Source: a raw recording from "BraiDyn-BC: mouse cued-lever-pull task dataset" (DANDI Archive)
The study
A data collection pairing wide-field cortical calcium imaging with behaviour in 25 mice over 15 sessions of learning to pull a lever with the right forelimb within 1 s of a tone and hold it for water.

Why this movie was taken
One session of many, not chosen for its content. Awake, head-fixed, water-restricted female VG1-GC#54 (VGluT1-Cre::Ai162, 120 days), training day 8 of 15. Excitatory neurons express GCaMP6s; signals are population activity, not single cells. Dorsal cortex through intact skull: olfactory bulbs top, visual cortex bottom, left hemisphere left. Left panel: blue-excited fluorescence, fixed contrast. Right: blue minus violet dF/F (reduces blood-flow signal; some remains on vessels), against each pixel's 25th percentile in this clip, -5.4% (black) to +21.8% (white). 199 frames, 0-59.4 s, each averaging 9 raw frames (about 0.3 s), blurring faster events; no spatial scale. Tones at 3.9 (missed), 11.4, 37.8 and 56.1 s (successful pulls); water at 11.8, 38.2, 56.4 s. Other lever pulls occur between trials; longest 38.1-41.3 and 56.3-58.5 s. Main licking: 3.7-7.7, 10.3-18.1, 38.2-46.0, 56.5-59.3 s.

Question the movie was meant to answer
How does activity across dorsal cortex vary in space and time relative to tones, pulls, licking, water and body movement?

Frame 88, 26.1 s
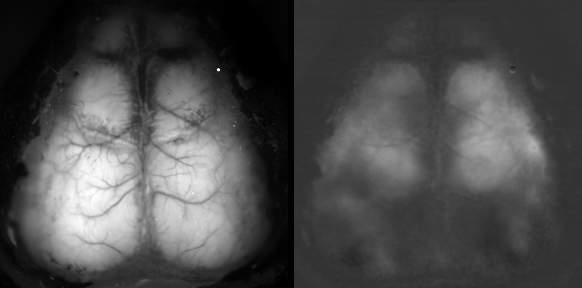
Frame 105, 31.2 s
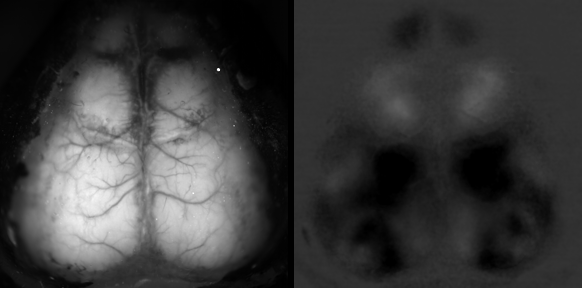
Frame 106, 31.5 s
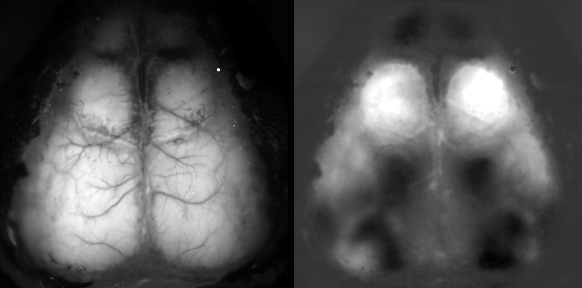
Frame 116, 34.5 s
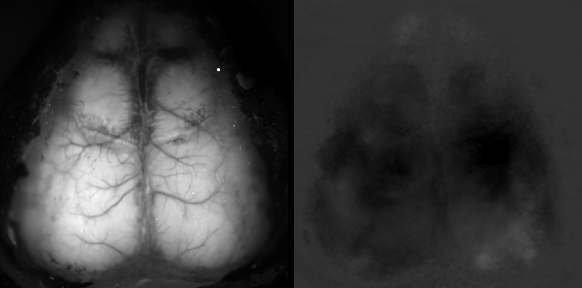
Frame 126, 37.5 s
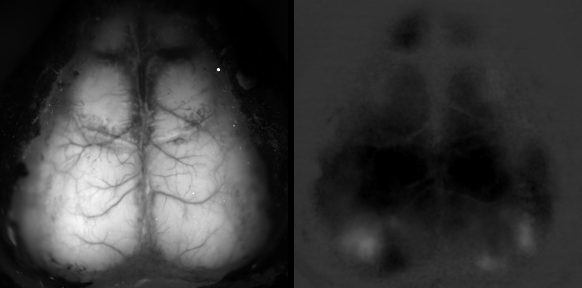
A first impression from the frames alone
Large bursts tend to follow directly from a widespread low, like down-to-up transitions in an awake mouse. Frames: a broad low immediately precedes several of the strongest events: 21.9 then 22.2 s, 37.5 then 37.8 s and 53.7 then 54.0 s in visual cortex, and 31.2 then 31.5 s in frontal cortex. Visual cortex is also low at 8.4 s before 9.0 s, and most cortex at 23.7 s before 24.3 s. Surges at 3.6 and 28.8-29.1 s build more gradually, so the rule is not universal. Established: quiet wakefulness can contain slow, locally synchronous silent-to-active transitions. Inference: the low and the burst may be two halves of one event, which different territories can express; the notes treat them separately.

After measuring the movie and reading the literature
Sudden cortical bursts often follow quiet spells
In one mouse's recording, 7 of 9 sudden bursts in visual cortex began while the rest of the cortex was unusually quiet, but this was weaker or absent in other mice and may mostly reflect that bursts and quiet both occur while the animal is still.

What could not be tested comes first. Whether these are down-to-up transitions needs electrical recordings; none exist here, and a slow calcium indicator averaged over 0.3 s and expressed against a 25th percentile cannot show silence. The state-matched test in the main movie is underpowered (4 quiet bursts) and did not reach significance (p 0.068).

What is seen. Visual cortex makes abrupt bilateral bursts, typically 10-20% dF/F in one frame, and frontal cortex one large burst. Before 7 of 9 visual bursts, cortex outside the visual area was in its lowest quarter; visual cortex itself was in only 4 of 9. So the first reader was right that a low usually comes before, but it lies chiefly in central, limb-related cortex rather than in the area about to fire. Before 37.8 and 54.0 s visual cortex was near baseline.

How general? In three sessions of this mouse the low exceeds surrogates with the same spectra. In three other mice it does not for visual bursts at the main threshold, and the mouse that hardly moved shows none at any threshold. Over six movies 21 of 50 visual bursts began from the lowest 15% of cortex-wide signal: more than 15%, yet a minority. Conversely 38 of 78 low runs were not followed by a burst within 0.6 s. Frontal bursts show the low in two of three movies with enough events.

Why? Central cortex is low whenever the mouse is neither pulling nor licking. Compared only with other quiet frames, the pooled low is small (p about 0.01), fades with a stricter definition of quiet (p 0.07-0.36), and weakens when frames are matched for the burst area's level (central p 0.067 or 0.45). A shared quiet state plus selecting steep rises is the likeliest account, but this is inferred and the surrogate result in mouse 54 counts against it. Movement onset follows 5 of 9 visual bursts within 0.65 s (p 0.031), not repeated for visual bursts elsewhere, though frontal bursts in one movie show it. Some lows follow a previous burst.

Could processing produce it? Projection: wide-field light mixes depth and neighbouring tissue, so breadth of a low is uncertain. Averaging: 0.3 s bins hide brief events and can make rises seem instantaneous, but would tend to raise, not lower, a pre-burst frame. Excerpting: one minute per session, so counts are small. The baseline does not affect ranks; clipping hides depth.

Nearest opened work, PMC9671502, reports a negative phase before self-initiated pulls. Left as new is only the pairing with visual bursts, in one mouse.

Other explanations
1) Down-to-up transition in wake, about 18%. For: abrupt rises; lows beyond phase surrogates in mouse 54; local slow activity in quiet wake is known (PMC6331430). Against: depth does not predict peak; 3 of 9 bursts start above visual median; absent for visual bursts in the stillest movie, rec_16131038, where it should be clearest. The deciding test (silence before bursts in electrical recordings) cannot be run. 2) Movement or arousal onset ending stillness, about 15%. For: 5 of 9 visual bursts followed by a pull or lick onset within 0.65 s (null 0.26, p 0.031); frontal bursts in rec_16131121 likewise (0.43 of 14 vs 0.20, p 0.015); arousal transiently depolarises V1 (PMC5883328). Against: no such link for visual bursts in the five other movies; after 9.0, 24.3 and 54.0 s the next onset is 1.3-2.3 s away. 3) Rebound from the previous burst's undershoot: bursts at 20.1, 22.2, 24.3 s are 2.1 s apart with troughs between; lows at 30.9 and 55.5 s follow 29.1 and 54.0 s. Explains some lows, not 37.5 or 53.7 s; about 4% as main cause. 4) Residual blood-flow signal, about 3%: too small and slow, though it may deepen post-burst troughs. 5) Epileptiform activity: not tested here; the paper reports finding no aberrant short large events.

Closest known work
Nearest opened: PMC9671502 (passages): wide-field calcium imaging in self-initiated lever-pull mice; after a lockout a single negative phase begins about 5 s before pulls, limb cortex most informative, visual least. Same: negative cortical phase in stillness before an event, limb cortex prominent. Differs: aligned to pulls, seconds long, no spontaneous visual bursts. PMC6331430 (opened, passages): review of large slow fluctuations in quiet wake, which can be local (V1 vs barrel cortex); electrical, not calcium. PMC9722264 (opened, passages): bursts alternating with silent periods, chiefly under anaesthesia, noted as possible in awake rest. PMC5883328 (opened, passages): arousal depolarises then hyperpolarises V1. PMC7758730 (not opened, abstract): wide-field low-frequency fluctuations suppressed with engagement. Left as new: only the pairing of a non-visual low with bilateral visual bursts, in one mouse; I did not find that exact pairing in print.

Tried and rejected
Duplicate frames: none. Blood flow as main source: unlikely. 'Visual cortex is always low before its own burst': rejected, 4 of 9. Deeper low gives bigger burst: not supported. Tone as trigger: 2 of 9 near a tone. Visual bursts announce actions generally: main movie only. Threshold dependence: main result stable at 4-10%. Circular shift judged too weak alone because it ignores state and selection; hence surrogates and quiet- and level-matched nulls. Corrected from my first version: 'the other movies do not repeat the action link' was too wide, since frontal bursts in rec_16131121 do; and level matching weakens rather than fully removes the effect.

